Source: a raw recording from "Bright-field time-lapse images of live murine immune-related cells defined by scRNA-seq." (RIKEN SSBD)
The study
The depositors filmed single live mouse cells, then isolated each with an automated cell picker and assigned its type by single-cell RNA sequencing. One set covers three cell lines (T cell, leukemia, hematopoietic progenitor); the other covers primary blood CD4+ T, CD8+ T and B cells.

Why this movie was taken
It is one of many recordings in a collection pairing label-free movies with sequencing-defined cell types; it was not chosen for a particular event and may be uneventful. It shows one cell typed as leukemia line, from what the file name suggests was a mixture of the three lines. Greyscale bright field, Nikon Ti2-E inverted microscope, 20x objective, one focal plane; brightness is optical contrast and depends on focus, not a reporter. 30 frames, 1 min apart, 0 to 29 min. The field is a 32 x 32 µm crop, enlarged 4x to 0.08 µm per pixel with fixed contrast; no frames dropped or averaged. The crop appears re-centred on the cell in each frame (inferred), so travel cannot be measured and surroundings may shift. Any other cell in view is of unknown type. No treatment or control is recorded; medium, temperature and substrate are unknown.

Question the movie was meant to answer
What do the outline, internal texture and behaviour of a live cell of this type look like over about half an hour without labels?

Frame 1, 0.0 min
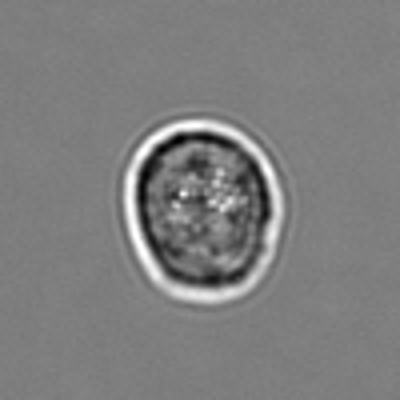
This is a single live mouse leukemia-line cell, a blood-lineage cell that normally grows in suspension. Such cells usually carry a large nucleus in a thin cytoplasm packed with mitochondria, vesicles and lipid droplets. A contractile actin cortex beneath the membrane holds the cell round against its internal pressure; where cortex or adhesion changes locally, the cell can ruffle, bleb or extend a protrusion. Over half an hour, the recording asks how stable this outline is and how much the interior rearranges in a cell whose identity comes from sequencing.

At the start the cell is compact, slightly oval and intact, roughly 11 by 13 µm, with no neighbour touching it. Its continuous, sharp border suggests a sealed membrane under cortical tension, with no blebs, uropod or lamellipodium. The one irregularity is a shallow dent on one flank, possibly a local cortical fold or the edge of a small bulge. Small refractile granules gather in two loose clusters in one half of the cell, probably vesicles or lipid droplets; without labels their identity is a guess. No nuclear boundary can be traced with confidence, and there is no cleavage furrow or clear metaphase plate, so the cell is probably in interphase. A single frame cannot show whether it is motile.

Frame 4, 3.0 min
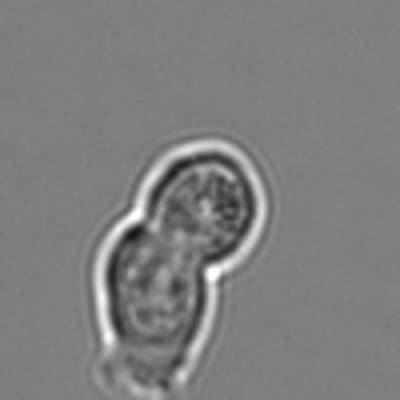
The cell has probably broken its round symmetry and begun amoeboid shape change, driven by actin protrusion at one end and cortical contraction behind it. For the first minute it stays rounded, though its granules regroup and the flank dent fades, so that dent was transient. By 2 min a faint, thin ruffle, probably actin-rich membrane, fans out from one side. A minute later an elongated body ending in a ragged ruffle lies on that same side, joined through a broad neck to a rounder lobe about 9–10 µm wide.

Cytoplasm was probably squeezed through the constriction toward the ruffle. Measured against the fixed background, the cell stayed within about 1 µm until 2 min; then the round lobe lies inside its original footprint, with its rear edge drawn in by about 4 µm, while the new body reaches at least 8 µm beyond the old outline. The two lobes together roughly match the original cell's estimated volume, and no border is clear across the neck, which also favours one reshaped cell. A neighbour arriving between frames remains possible. Division is less likely: I see no separated chromosome masses, and only one end ruffles. Nuclear position is unclear.

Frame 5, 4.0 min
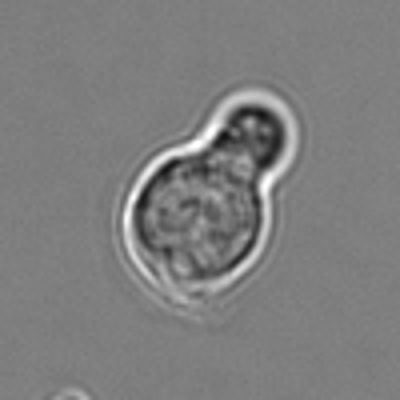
The cell has carried its shape change forward by moving most of its contents through the neck into the ruffling end, leaving a small bulb behind. The former large lobe has shrunk from about 9–10 µm to about 6 µm, while the ruffling body has swollen and rounded to about 10 µm. This reciprocal change, with texture continuous through a narrower neck, strengthens the one-cell reading and makes an arriving neighbour or a division less likely.

Actomyosin contraction around the neck and rear probably drives this flow; in other amoeboid leukocytes, such a trailing bulb becomes a uropod. Dense material and a few refractile granules remain in the bulb. The nucleus has probably entered the larger body, since the bulb looks too small for it, but no nuclear edge is clear. The ragged front has shrunk to thin membrane folds, suggesting that the ruffle is retracting or being filled by cytoplasm. Against the fixed background the rear has come forward by about 2 µm with no clear gain at the front, so the contents move forward more than the leading edge does.

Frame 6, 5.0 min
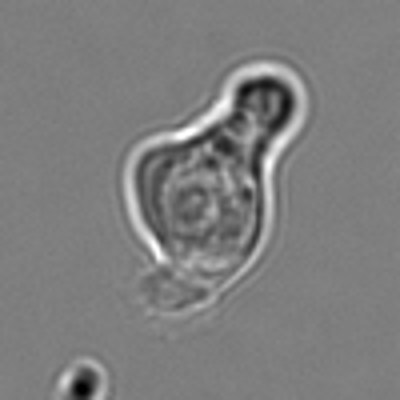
The cell has polarised further, stretching from roughly 17 to 21 µm by pushing out its front while its rear bulb lags. A low-contrast, granule-free sheet has spread beyond the leading margin. It is probably a lamellipodium or ruffle in which branched actin excludes organelles. The earlier suggestion that the ruffle was retracting fits, at most, a brief pause.

The neck has drawn out into a taper and the bulb has shrunk slightly, to about 5 µm, so contents are probably still moving forward. Dark bodies now lie in the taper, and a rounded zone with a central ring occupies the main body, possibly the nucleus and a nucleolus. That supports the idea that the nucleus lies ahead of the neck.

Measured against the fixed background, the bulb has stayed within about 1 µm while the front advanced about 4 µm. The rear is therefore probably adhered, with the front pulling against it.

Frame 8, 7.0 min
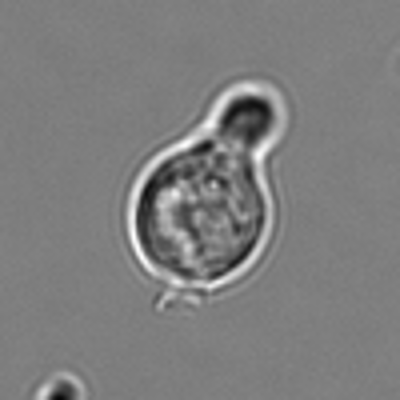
The cell has lost its advance: its front collapsed and withdrew, and the main body rounded up. By 6 min the broad sheet had narrowed to a spike while the cell was still about 21 µm long. Over the next minute the front pulled back, shortening the cell to about 16 µm and leaving only a small curled membrane fold, probably a ruffle remnant.

Against the fixed background, the front lost roughly 4 µm, about what it had gained, while the bulb shifted by less than 1 µm. The sheet probably gripped the substrate too weakly to pull the rear forward, so this was a failed step, not travel. Actin disassembly with actomyosin contraction probably drove the recoil.

The dark neck granules now lie mostly in the back of the body, consistent with cytoplasm still passing forward, yet a bulb of about 4–5 µm persists. The possible nuclear zone is no longer distinct, perhaps because the rounded cell is thicker or has moved in focus.

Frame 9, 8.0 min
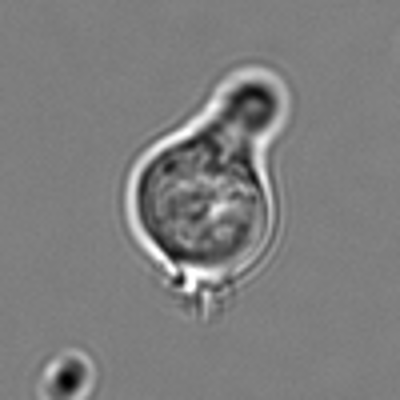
The cell has started a second protrusion at the same end, so the collapse was a reset of the front rather than a loss of polarity. A clear, granule-free rim now separates the dense cell body from the outer membrane along the front and one flank, tapering to a ragged tip with a thin spike. It is probably newly assembled actin that excludes organelles, with a fold or microspike at its tip. A bleb could also make a clear rim, but its edge would usually be smoother.

Measured against the nearby particle, the tip has gained roughly 2 µm while the bulb has moved little, so the rear still lags. The bulb persists at about 4 µm, and its junction with the body is now a smoother taper, with a dark strand reaching into the body. The interior is extensively rearranged: the previous refractile arc is gone, probably through cytoplasmic stirring or rotation, though a focus shift could contribute. The nucleus remains unresolved.

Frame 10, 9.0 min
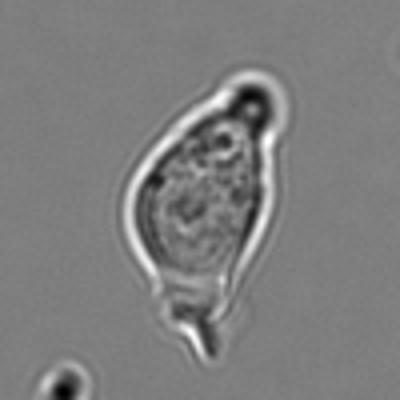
The cell has extended its second protrusion and concentrated it at the front, where a granule-free collar now narrows to a spike about 3 µm long. The clear rim along the flank has gone, so protrusion is probably confined to an actin-rich leading end, with the spike a folded ruffle or a bundled microspike. The cell has lengthened from about 18–19 to 22 µm, and its tip has gained roughly 3 µm against the fixed background. The bulb has not followed, so the cell has stretched without travelling.

The body has slimmed toward both ends and the waist behind it has filled out, merging into a continuous taper. The bulb has shrunk to about 3 µm, probably as contraction or tension drew its contents into the body. Larger granules cluster near the bulb, while a smoother zone with a dark central patch lies farther forward, possibly the nucleus and a nucleolus. A nucleus ahead of the organelles is common in crawling leukocytes, but its edge remains uncertain.

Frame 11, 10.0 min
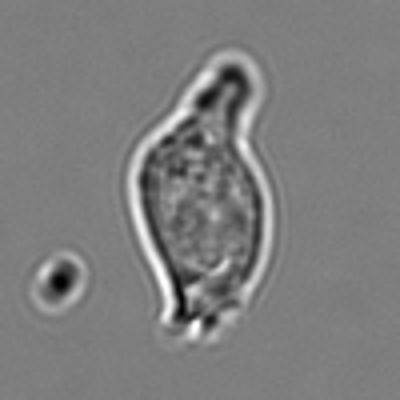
The cell has begun to travel rather than just stretch. Against the fixed background, its tail and front have both advanced about 7–8 µm in a minute, whereas earlier the rear stayed put, so the rear has probably released its grip. Overall length is nearly unchanged, at about 22 µm, so the whole cell moved as one along its own axis. Crawling T cells on an adhesive surface are similarly stop-and-go, moving at anything from under 1 to more than 40 µm/min (PMC3428288). Because the small particle nearby did not move with the cell, a general drift does not explain the shift.

The front has replaced its single spike with a ragged, mostly granule-free margin about 6 µm wide, bearing several small folds. This is probably an actin-rich ruffle spreading as the spike retracts or folds back. Behind the body, the rounded bulb has drawn out into a longer, tapered tail resembling a uropod, probably through rear contraction combined with drag. Granules still cluster where tail meets body, preserving the front–rear organisation, but the dark central patch has lost definition, so the possible nucleus remains unresolved.

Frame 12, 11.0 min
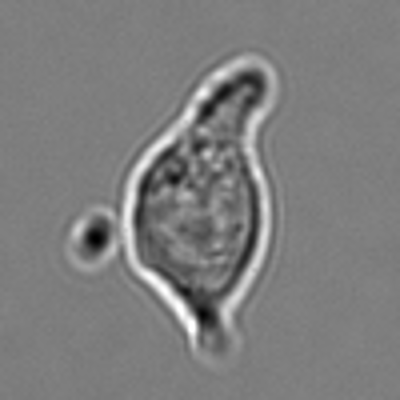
The cell has kept travelling for a second minute. Against the fixed background, its tail, body and front have all advanced roughly 4–5 µm in the same direction, with the front gaining slightly more. The nearby particle, now beside the cell's flank, has not moved, so this is the cell's own displacement, most likely crawling with a released rear.

The front has gathered its broad, folded ruffle into a narrow protrusion about 2–3 µm wide, with dense material at its base and a faint, granule-free lobe at its tip. Actin-driven protrusion has probably been restricted to a smaller site while the neighbouring folds retracted. The front thus alternates between spike and ruffle, keeping one axis but not one stable shape.

Refractile granules now crowd the rear of the body and the base of the curved uropod-like tail. Ahead of them lies a smoother, rounded zone with faint curved lines along its front, probably the nucleus. That again supports a nucleus-forward arrangement, though its edge is incomplete.

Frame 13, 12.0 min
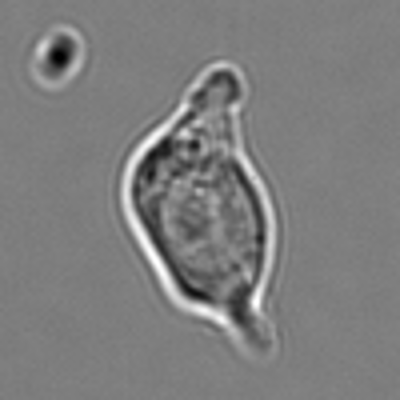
The cell has kept its polarity but bent its axis, and has crawled on about three times faster. Against the fixed background its tail and front moved about 15 µm in this minute, after roughly 7 and 4–5 µm in the previous two. The particle beside its flank a minute ago was passed and now lies level with the tail, without having moved itself. Length is nearly unchanged at about 22–23 µm, so the rear kept pace with the front. Such bursts lie within the stop-and-go speeds recorded for crawling T cells (PMC3428288).

The leading protrusion remains a narrow, granule-free finger with a dense base, but now points about 4 µm to one side of its former position within the cell. Actin assembly has probably favoured one side of the front, steering the cell. The uropod-like tail has shortened into a small knob, consistent with rear contraction. Granules stay crowded ahead of it, while a smoother oval with a dark central patch is better outlined along one side, strengthening the nucleus-forward reading.

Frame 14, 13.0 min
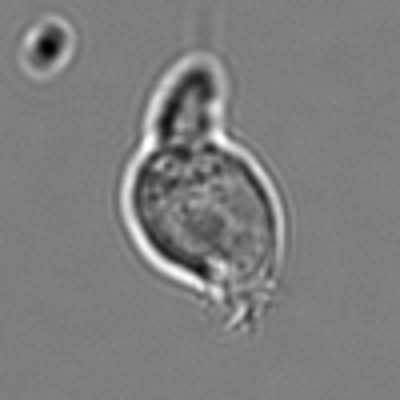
The cell has paused its advance and remodelled both ends without losing polarity. Against the fixed background, front and tail have each shifted by only about 1 µm, with the front edging back rather than forward. The halt comes straight after the fastest minute so far, as in stop-and-go crawling.

The leading finger has given way to a ragged, folded ruffle about 4–5 µm wide, so actin-driven protrusion has probably spread across a broader front again. At the rear, the gradual taper has become a distinct lobe about 5–6 µm wide behind a sharp neck, while the body has rounded. Actomyosin contraction at the neck probably formed this shape, so last minute's tail shortening was temporary. A faint streak behind the lobe could be a retraction fibre holding the rear.

Granules remain crowded ahead of the neck and the dark central patch persists farther forward, again favouring a nucleus-forward arrangement.

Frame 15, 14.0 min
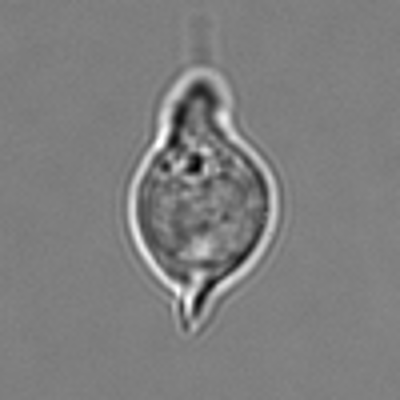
The cell has streamlined again and resumed its advance, with its protrusion focused and its rear contents drawn into the body. Against the fixed background, tail and front have both moved about 8 µm in the minute. The off-axis ruffle has condensed into one central, folded spike about 3 µm long, probably a narrow site of actin assembly, so the earlier bend has straightened. At the rear, the sharp neck has opened into a smooth taper behind a smaller lobe, as expected if contraction is pushing cytoplasm forward. Overall length has fallen only slightly, to about 20 µm.

The small particle has been left out of view, as expected from this displacement. The faint streak still trails directly behind the tail even though the tail has moved on, consistent with a retraction fibre being drawn out or dragged, though possibly just out-of-focus membrane.

Granules have gathered at the tail junction beside one conspicuous dark body, perhaps a lipid droplet or vesicle. The smoother zone ahead fits the nucleus-forward reading, but the dark central patch has faded and no complete nuclear edge appears.

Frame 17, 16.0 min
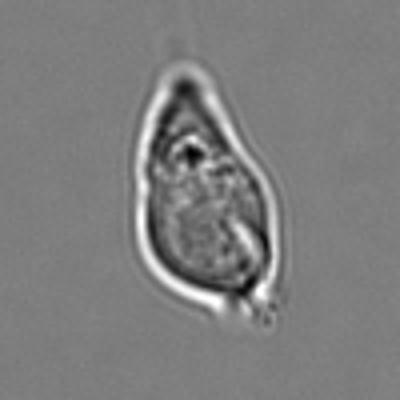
The cell has paused and kept its front–rear polarity while probably searching for direction, switching protrusion from one side of its front to the other. By 15 min the central spike had opened into a thin, granule-free sheet on one flank, with a fine projection about 4 µm long, probably an actin-rich lamellipodium with a folded or bundled edge. A minute later that side is smooth, and a ragged ruffle about 3 µm wide occupies the opposite corner. Against the fixed background the tail stayed within about 2 µm over these two minutes, while the body shifted about 3 µm sideways toward the new ruffle. Local actin disassembly and new assembly therefore explain the switch better than a rolling cell. A bright oblique band behind the new ruffle is probably a membrane fold or groove.

The rear lobe and neck have merged into a smooth, wedge-like taper, as expected if contraction drove cytoplasm forward. The conspicuous dark body remains at the tail's base, and the smoother, possibly nuclear zone still lies ahead. The trailing streak has faded to a short stub at the tail tip, so a retraction fibre may be shortening or leaving focus.

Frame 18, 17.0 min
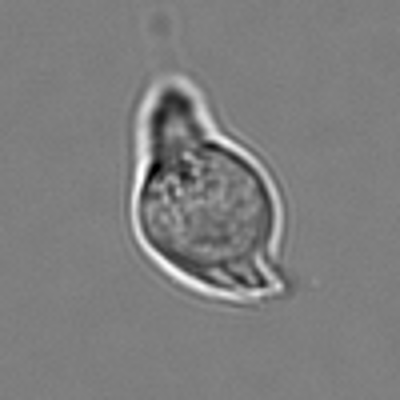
The cell has drawn its rear forward, gathering its contents into a rounded body and constricting again behind it, while its front stays active. Against the fixed background the tail advanced about 4 µm and the front only about 1–2 µm, so overall length fell from about 20 to 18 µm. The wedge-like rear has become a lobe about 5 µm wide behind sharp shoulders. Actomyosin contraction at the neck probably reshaped the rear, as at 13 min, so the neck appears to form and relax repeatedly. The lobe is blurred, so it may have lifted out of focus.

At the front, the small ragged ruffle has become a granule-free beak on the same side, crossed by several ridges, probably actin-supported membrane folds. The protrusion therefore grew here rather than switching sides. A curved inner border separates it from the body, and granules crowd near the neck; the smoother region between could be the nucleus.

The trailing streak is clearer again, ending in a faint rounded spot about 4 µm behind the tail. The spot lies where the tail tip sat a minute earlier, as expected if a retraction fibre or a shred of membrane was left as the rear pulled away; out-of-focus debris remains possible.

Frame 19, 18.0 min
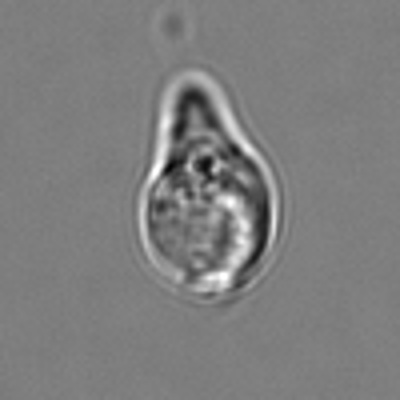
The cell has lost its pointed front and probably drawn that membrane back against its body, in another front reset without loss of the tail. The ridged beak is gone and the leading end is smoothly rounded. A bright curved band now runs from mid-flank to the front, with a granule-free crescent about 2 µm wide outside it. This is probably a ruffle folded over the body or a thin actin-rich rim spreading along the flank, although a shallow bleb or rotation of the cell could look similar.

The rear shoulders have relaxed into a smooth taper, again showing that the neck is temporary, while length falls slightly, to about 17 µm. The conspicuous dark body stands out at the tail's base, perhaps because it moved into focus, and the smoother, possibly nuclear zone lies ahead.

The faint spot remains about 4 µm behind the tail, but the streak between them is scarcely visible. Against the fixed background, cell and spot have each advanced about 2 µm, so the spot is not fixed debris; it is more likely membrane dragged on a thin fibre.

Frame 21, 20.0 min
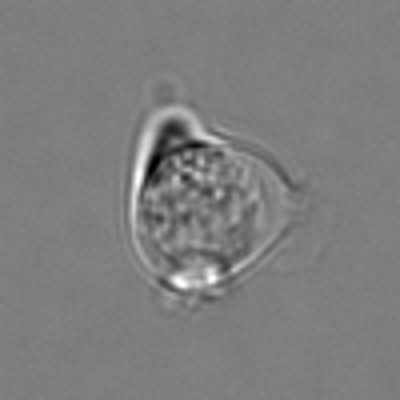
The cell has probably redirected protrusion from its old front toward one flank, beginning to turn its axis, and has slipped backward as it did so. At 19 min the smooth front burst into a ragged ruffle about 11 µm wide, with its longest folds at one corner. This favours the folded, actin-rich membrane reading of the 18 min band over a bleb. A minute later most of the ruffle has withdrawn to a bright fold and a few fringes, while a granule-free, tent-like sheet extends about 3 µm from the flank nearest that corner, probably a new lamellipodium.

Against the fixed background the cell barely moved in the first minute, then its body retreated about 5 µm and its tail about 3–4 µm tailward. The old front has therefore probably lost its grip, leaving rear tension or passive drag to pull the cell back. The tail has shortened to a stub and overall length has fallen from about 17 to 14 µm. The body looks finer-grained and lower in contrast, consistent with flattening or a focus shift. The dark tail-base body is no longer distinct, and no nucleus can be traced.

The trailing spot has closed from about 4 to 1.5 µm behind the tail, mainly because the tail backed toward it; the spot itself moved only about 1 µm each minute.

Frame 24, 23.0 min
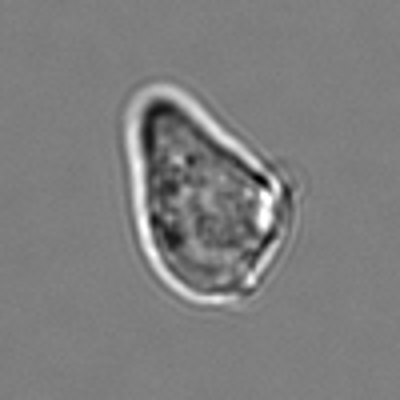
The cell has turned by consolidating a new front between the old leading end and the flank, but it lost ground while doing so. Against the fixed background it slid about 9 µm further tailward by 22 min, then recovered only about 2 µm. The new front was probably not gripping the substrate; recoil along a rear tether would fit, though passive drag is possible. By 21 min the tent-like sheet had withdrawn and a ragged cluster of folds filled the corner beside it. At 22 min the front faced farther toward that flank, as a clear rim about 6 µm wide with a thin spike at each edge. Because the tail stayed at the rear of the body while the front swung, local actin assembly and retraction explain this better than whole-cell rolling.

By 23 min the spikes had withdrawn to bright folds on a low, blunt rim, probably a pause in protrusion. The rear formed a distinct lobe at 22 min, then broadened into a wedge, another cycle of neck constriction and relaxation.

Granules and dark bodies now lie behind the new front, along the rear and opposite flank, with a smoother, possibly nuclear zone ahead, so the interior has probably reoriented too. The trailing spot merged with the tail's bright rim at 21 min as the gap closed, and no separate spot is visible afterwards.

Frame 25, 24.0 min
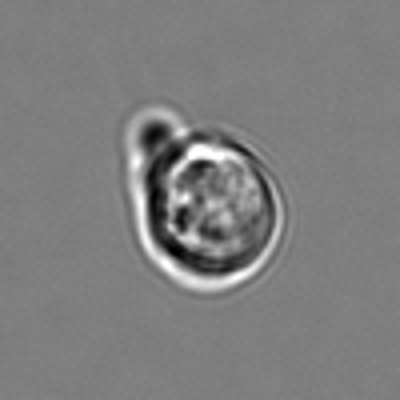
The cell has pulled in its new front and gathered its contents into a rounded body, so the consolidation reported at 23 min did not last. The folds and blunt rim are gone, leaving a smooth margin around a body about 10 by 12 µm. The wedge-like rear has narrowed abruptly into a knob about 3–4 µm wide, probably through another actomyosin contraction at the neck that drove cytoplasm forward. Against the fixed background the tail came forward about 2 µm while the cell as a whole hardly moved. The persistent tail argues against complete loss of polarity.

A bright, curved band now lies near the tail-side shoulder, with a granule-poor crescent outside it, resembling the 18 min reset. It could be the former front membrane folded back, or a shallow bleb; rolling could also have moved it. The interior has regrouped into a rounded, coarse-textured zone about 8–9 µm across. This could include the nucleus, but the stronger contrast fits a thicker, rounded cell or a focus shift, so its edge cannot be taken as a nuclear envelope.

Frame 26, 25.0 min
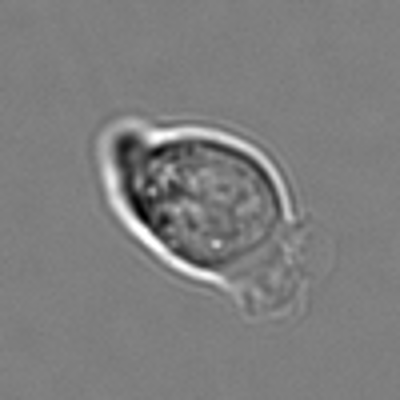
The cell has rebuilt a broad front directly opposite its tail, so the rounding at 24 min was another brief reset within a lasting front–rear polarity. A ragged, folded sheet about 7 µm wide now extends about 5 µm beyond the body, probably new branched actin pushing out a membrane ruffle. Its folds and uneven edge argue against a bleb. The cell has lengthened from roughly 14–15 to 20 µm. Against the fixed background its tail has not moved, so this is a stretch from an anchored or idle rear, not yet travel.

A smooth, curved border separates the body from the nearly organelle-free sheet. The bright band near the tail-side shoulder has gone; because the ruffle arose elsewhere, that band need not have been stored front membrane. The tail knob has partly merged into the body, as expected if the neck is relaxing again.

Granules crowd toward the tail, apart from one refractile granule farther forward, leaving a smoother zone ahead that could contain the nucleus. Lower interior contrast fits a flatter cell or a focus shift, and no nuclear edge is traceable.

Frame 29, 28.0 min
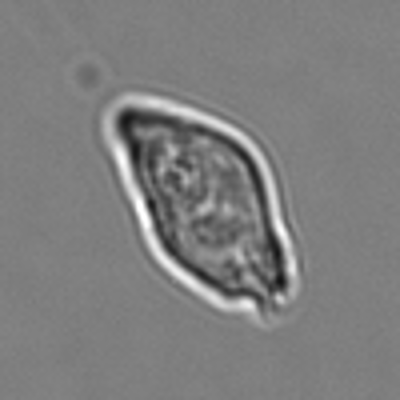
The cell has reset its front once more and then set off along its new axis. By 26 min the broad ruffle had shrunk to faint fringes while a straight spike about 5 µm long projected from the other front corner, probably a folded membrane sheet or bundled microspike. A minute later the spike was gone and a small tuft marked the original side. Until then the cell had moved less than about 4 µm against the fixed background. In the last minute it advanced about 10 µm, front and tail together, while that side became a narrow, notched front with folds running into the body. Protrusion has probably concentrated there, now with enough grip to pull the rear along.

The rear made a distinct lobe holding dark granules, then opened into a smooth taper as the cell became a spindle about 21 µm long. This fits another contraction–relaxation cycle, with granules entering the body. The smoother zone ahead again favours a forward nucleus, though its edge remains uncertain.

A faint trailing spot reappeared at the tail by 26 min and now lies about 3 µm behind it, with a streak continuing faintly beyond. The spot moved about 8 µm with the tail in the last minute, so it is probably a swelling on a tether or retraction fibre rather than loose debris.

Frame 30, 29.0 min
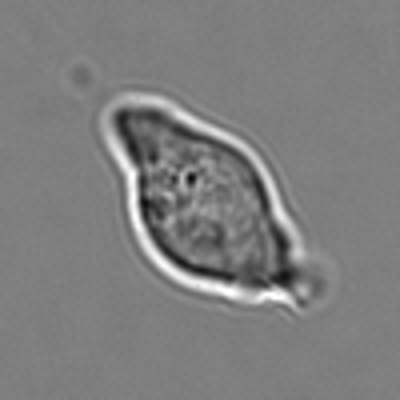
The cell ends the recording polarised and crawling fast, with its rear constricting again while it concentrates protrusion at the same front. Against the fixed background, tail and body have advanced about 12 µm in this minute along the new axis. The smooth rear taper has become a blunt lobe about 5 µm wide behind paired shoulders, probably through renewed actomyosin contraction at the neck, and the body ahead has rounded. The notched front has tightened into a short, folded beak with a granule-free base behind a curved inner border, as expected for actin-rich membrane. A blurred, ringed spot at its tip could be membrane lifted out of focus, a small bleb or a particle the cell has met.

Granules, including one conspicuous dark body, lie behind a smoother zone, again favouring a forward nucleus without proving it. The trailing spot stays about 3 µm behind the tail, so it has moved about 11 µm with it; a bead on a tether or retraction fibre attached to the rear fits best.

Over half an hour, the front and neck repeatedly reformed within one lasting axis that turned at least once, and the cell ended nearly 60 µm from where it began after alternating runs, pauses and one backward slip.

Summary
This leukemia-line cell crawls as amoeboid leukocytes do, in runs and pauses. Actin assembly probably pushes out a thin front while actomyosin contraction shapes the rear. Neither was labelled, so both are inferred.

The cell was round at 0 min, ruffled faintly by 2 min and had two lobes by 3 min. By 4 min most of its contents had apparently passed through the neck, leaving a rear bulb. A first extension (5 min) collapsed by 7 min, and a second began at the same end by 8 min, all with the rear nearly fixed. From 9 to 12 min the whole cell moved about 27 µm against the fixed background, paused at 13 min and moved another 8 µm by 14 min. A small particle stayed still throughout its visible passage, so this was not drift.

Thereafter the front alternated between spike, ruffle and smooth edge, with resets at 18 and 24 min, and progress slowed. It swung toward one flank at 20–23 min while the tail persisted, and between 19 and 22 min the cell slipped back about 14 µm. It then ran about 21 µm along the new axis from 27 to 29 min. The rear repeatedly formed a necked lobe and relaxed again. The cell ended polarised, nearly 60 µm from its start.

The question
The movie answers the question partly. It clearly shows this cell's outline and behaviour: smooth and round at 0 min, about 11 by 13 µm, then mostly polarised and up to about 22–23 µm long. The front is folded and granule-free and the rear is lobed or tapered (8, 13 and 29 min), with protrusion moving to one flank at 20 min. Although the crop follows the cell, a faint fixed background pattern shows that it crawled, at up to about 15 µm/min, within the stop-and-go range reported for T cells (PMC3428288). Internal texture is only partly resolved. Granules and dark bodies often crowd toward the rear, with a smoother, possibly nuclear zone ahead (13 and 29 min), but no complete nuclear edge appears. One cell cannot define its type: of two other recordings of this line, one shows a similar tailed, travelling cell and the other a nearly round cell that ruffles. Nothing here separates it from the other lines.

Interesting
1. The tail outlasts many fronts. The front reset repeatedly and the axis turned roughly 50–55° between 8 and 29 min, yet one rear persisted. A stable rear contractile domain may maintain polarity; I am moderately confident. Imaging myosin light chain and F-actin while inhibiting ROCK would test this.

2. Shape change and travel are separable. The front advanced and collapsed at 5–7 min and stretched at 9 and 25 min without the rear following, while the runs moved both ends together. The backward slip at 19–22 min came as the front was reset. Grip on the substrate, rather than protrusion alone, may decide when the cell travels; I am confident of the movements but less so of the cause. Interference reflection or an integrin reporter would show when front and rear attach. The neck also formed and relaxed repeatedly (13, 17, 22, 24 and 29 min), and a myosin reporter with blebbistatin would test whether its contraction precedes rear release.

3. A streak and spot intermittently trail the tail (13–20 and 26–29 min). The spot followed the tail for about 8 and 11 µm in the last two minutes, so it is probably a swelling on a tether or retraction fibre; I am moderately confident. Migrasomes form on such fibres in many migrating cells (PMC11473597), but nothing here identifies one. The tether may also have helped pull the cell back at 19–22 min, which is a guess. A membrane dye, z-stacks and a tetraspanin reporter would test both.

